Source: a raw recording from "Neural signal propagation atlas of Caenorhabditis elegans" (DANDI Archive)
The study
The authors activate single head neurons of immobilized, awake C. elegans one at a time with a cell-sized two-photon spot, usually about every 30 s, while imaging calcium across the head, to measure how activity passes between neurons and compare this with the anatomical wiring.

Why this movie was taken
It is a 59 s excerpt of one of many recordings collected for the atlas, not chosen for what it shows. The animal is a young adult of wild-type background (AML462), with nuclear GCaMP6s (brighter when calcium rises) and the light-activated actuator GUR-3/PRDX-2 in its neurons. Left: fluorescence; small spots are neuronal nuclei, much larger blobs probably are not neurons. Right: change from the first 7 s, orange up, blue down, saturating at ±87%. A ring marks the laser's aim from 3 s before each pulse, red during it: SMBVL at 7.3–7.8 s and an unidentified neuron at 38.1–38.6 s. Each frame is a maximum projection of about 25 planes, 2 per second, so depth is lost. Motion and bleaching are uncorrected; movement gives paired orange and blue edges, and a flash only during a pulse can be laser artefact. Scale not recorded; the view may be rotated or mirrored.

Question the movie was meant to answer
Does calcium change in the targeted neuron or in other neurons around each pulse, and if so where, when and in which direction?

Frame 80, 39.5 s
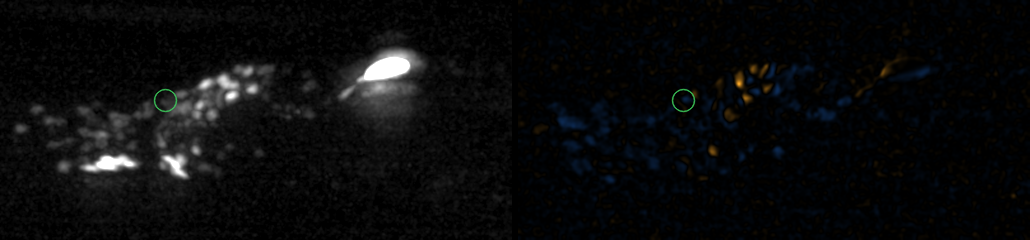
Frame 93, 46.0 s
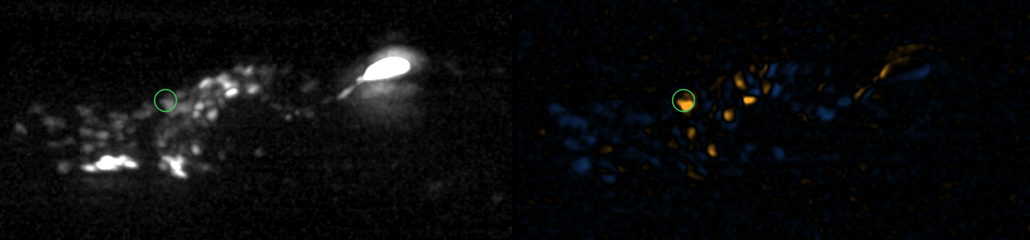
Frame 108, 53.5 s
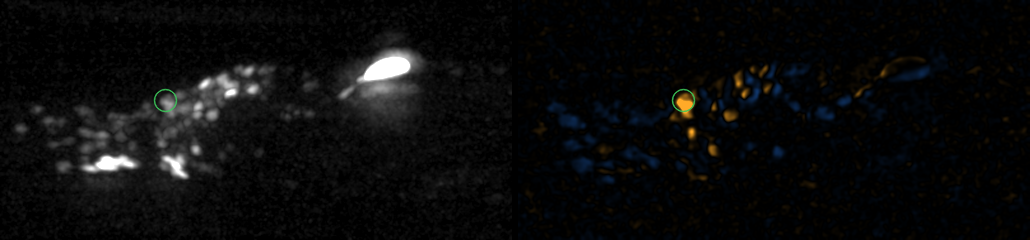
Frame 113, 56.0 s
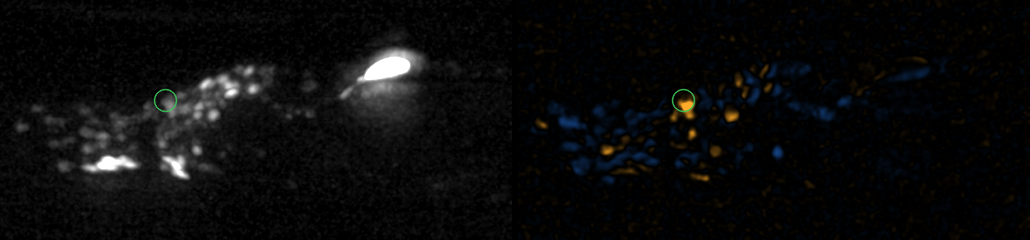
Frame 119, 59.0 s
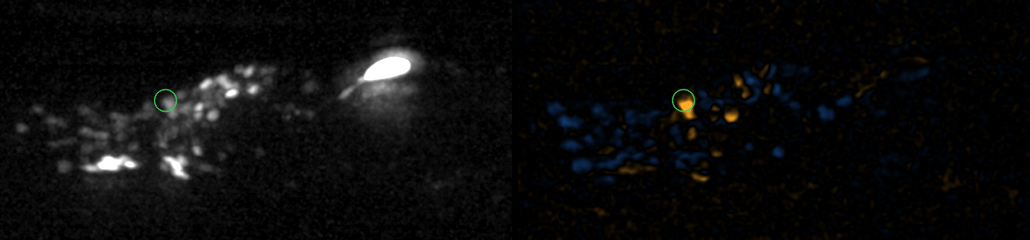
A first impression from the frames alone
A half-second pulse is followed 3-4 s later by a threefold calcium rise that stays high for the rest of the movie. The frames show a gain from about 42 s that reaches its plateau by about 47 s and has hardly decayed by 59 s, more than 20 s after the pulse. No equally strong loss lies alongside. Nuclear GCaMP6s would normally fall over seconds once calcium entry stops, so entry probably continues. My inference is a prolonged depolarized state, lingering GUR-3/PRDX-2 signalling, or recurrent network drive. The aim near SMBVL had a similar lag but a smaller response that returned to baseline, so the cell or its circuit may set the duration.

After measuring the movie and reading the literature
Brief pulse, delayed glow that does not fade
In one trial in one worm, a nucleus-sized spot overlapping the laser's aim began to brighten about four seconds after a half-second pulse, became more than three times brighter, and stayed bright for the remaining 13 seconds of the clip; what keeps it bright was not tested.

Did a half-second pulse leave a nerve cell active long after the light was gone? The decisive tests, a repeat of this target, a true sham, depth and a strain without the actuator, could not be run. What follows is one spot, one pulse, one worm.

The brightening is real. A nucleus-sized spot overlapping the second target was flat for 38 s and ignored the first pulse. It crossed 3 SD at 42.0 s, reached half its gain at 44.0 s, and averaged 3.4 times baseline from 46 to 59 s with almost no decline. Of 55 spots in the field it was the only one to double and hold after this pulse; none did after the first pulse or at four overlapping sham times. Sideways drift does not explain it: local light rose by the amount gained and no compensating loss lay nearby.

Several measurements complicate the story. The gain peaks half a ring radius from the aim. Light near the aim fell after the pulse, beyond anything in 45 earlier comparisons, probably bleaching. The lit nucleus may thus be the target seen off-centre, or a neighbour. Two nearby places rose later, but neither passed the field-wide test, so I do not claim spread. SMBVL's small rise also lingered, with 75% left at 18-20.5 s, although drift and dimming blur it.

Other movies show both outcomes. Of seven responses large and long enough to judge, three kept at least 70% of their peak gain and four did not. The decaying ADER and ADLR responses show this indicator can fall within about 17 s. The two other sustained cases come from one worm; there, 12 of 68 spots rose together after the RMDVR pulse, so that case may be a broad change of state.

The maximum projection hides depth, so it could shift the apparent position, mix two nuclei, or let axial movement mimic part of the rise. The clip ends 20 s after the pulse and truncates the plateau. The frame averaging affects only the change panel, which I did not measure.

Continuing drive, network or intrinsic, is the leading account (about 45%, inferred). Lingering actuator signalling or slow clearance is close behind; damage, coincidence and axial movement remain. The source paper (PMC10632145) already says response shapes vary; its figures were unavailable. Bistable plateaus are known for RMD and modelled in PMC6602206. What is left as new is one unidentified example. A 3D trace across repeated pulses in the full recording would be the first test.

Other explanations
1. Lingering GUR-3/PRDX-2 or second-messenger signalling, or slow calcium clearance, in the directly stimulated cell: about 30%. For: actuator in every neuron; the only strong riser lies in the ring. Against: responses made by the same actuator fall within about 17 s in ADER and ADLR; the gain is off-aim. Cell differences could rescue it.
2. Laser damage or oxidative stress: about 12%. For: aim dimming and no recovery in the clip. Against: smooth delayed onset. Not excluded.
3. Coincident spontaneous activity: about 7%. For: one trial; spontaneous rises occur in other worms, up to 10 of 68 spots at a sham time in other2. Against: 0 of 55 at the shams here, and the location.
4. Axial movement or a cell coming into view: about 6%. Against: no loss, stable neighbours; a projection cannot rule it out.
5. Laser flash: excluded; it lasts one frame and is over by frame 79.
The dimming is most simply photobleaching; inhibition or axial shift are not excluded.

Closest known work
Nearest opened: PMC10632145, same strain, method and dataset; reports variable response shapes; does not describe this event in the passages read.
PMC11228852 (TWISP, opened passages): says GUR-3-dependent transients rise and fall like odour responses and that the actuator mechanism is unsettled; this event does not fall within 20 s.
PMC6602206 (opened passages): models RMD plateau potentials and a depolarised state persisting after the stimulus, citing Mellem 2008; it concerns voltage, and this cell is not identified as RMD.
PMC2697921 (Mellem 2008): tried, not available.
PMC6401061, PMC8139836: abstracts only; regenerative ASEL depolarisation, and feedback-sustained AIY activity.
Left as new: only one further, unidentified example of a delayed, long-lasting response to a single-cell pulse.

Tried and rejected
Rejected after testing: laser flash, saturation, lateral drift, a response to pulse 1.
Withdrawn after the field-wide test: ordered recruitment of neighbours as evidence for network spread; RMDVR as a clean single-cell repeat; a difference between cell classes, since the 7 usable responses come from 6 or fewer cell types in 5 worms.
Weakened: the size of the aim dimming, which depends on where it is measured.
Inconclusive: a fixed two-Gaussian fit (aim component 8.8, 4.0, then 11.5; lower component 5.0, 6.8, then 28.5), because the sources overlap. The faint pre-pulse cell fitted at about (167.5,100.5) is within a nuclear width of the gain, so one off-centre nucleus is possible.
The field-wide test is strict on timing and level and missed ADLR, ADER in other6 and RMDVR-like slow onsets at 2-fold or 1.5-fold in places, though it did find ADER in other3, so its misses are not proof of absence. A check stopped on an index error after its main numbers; timing was redone in a check.

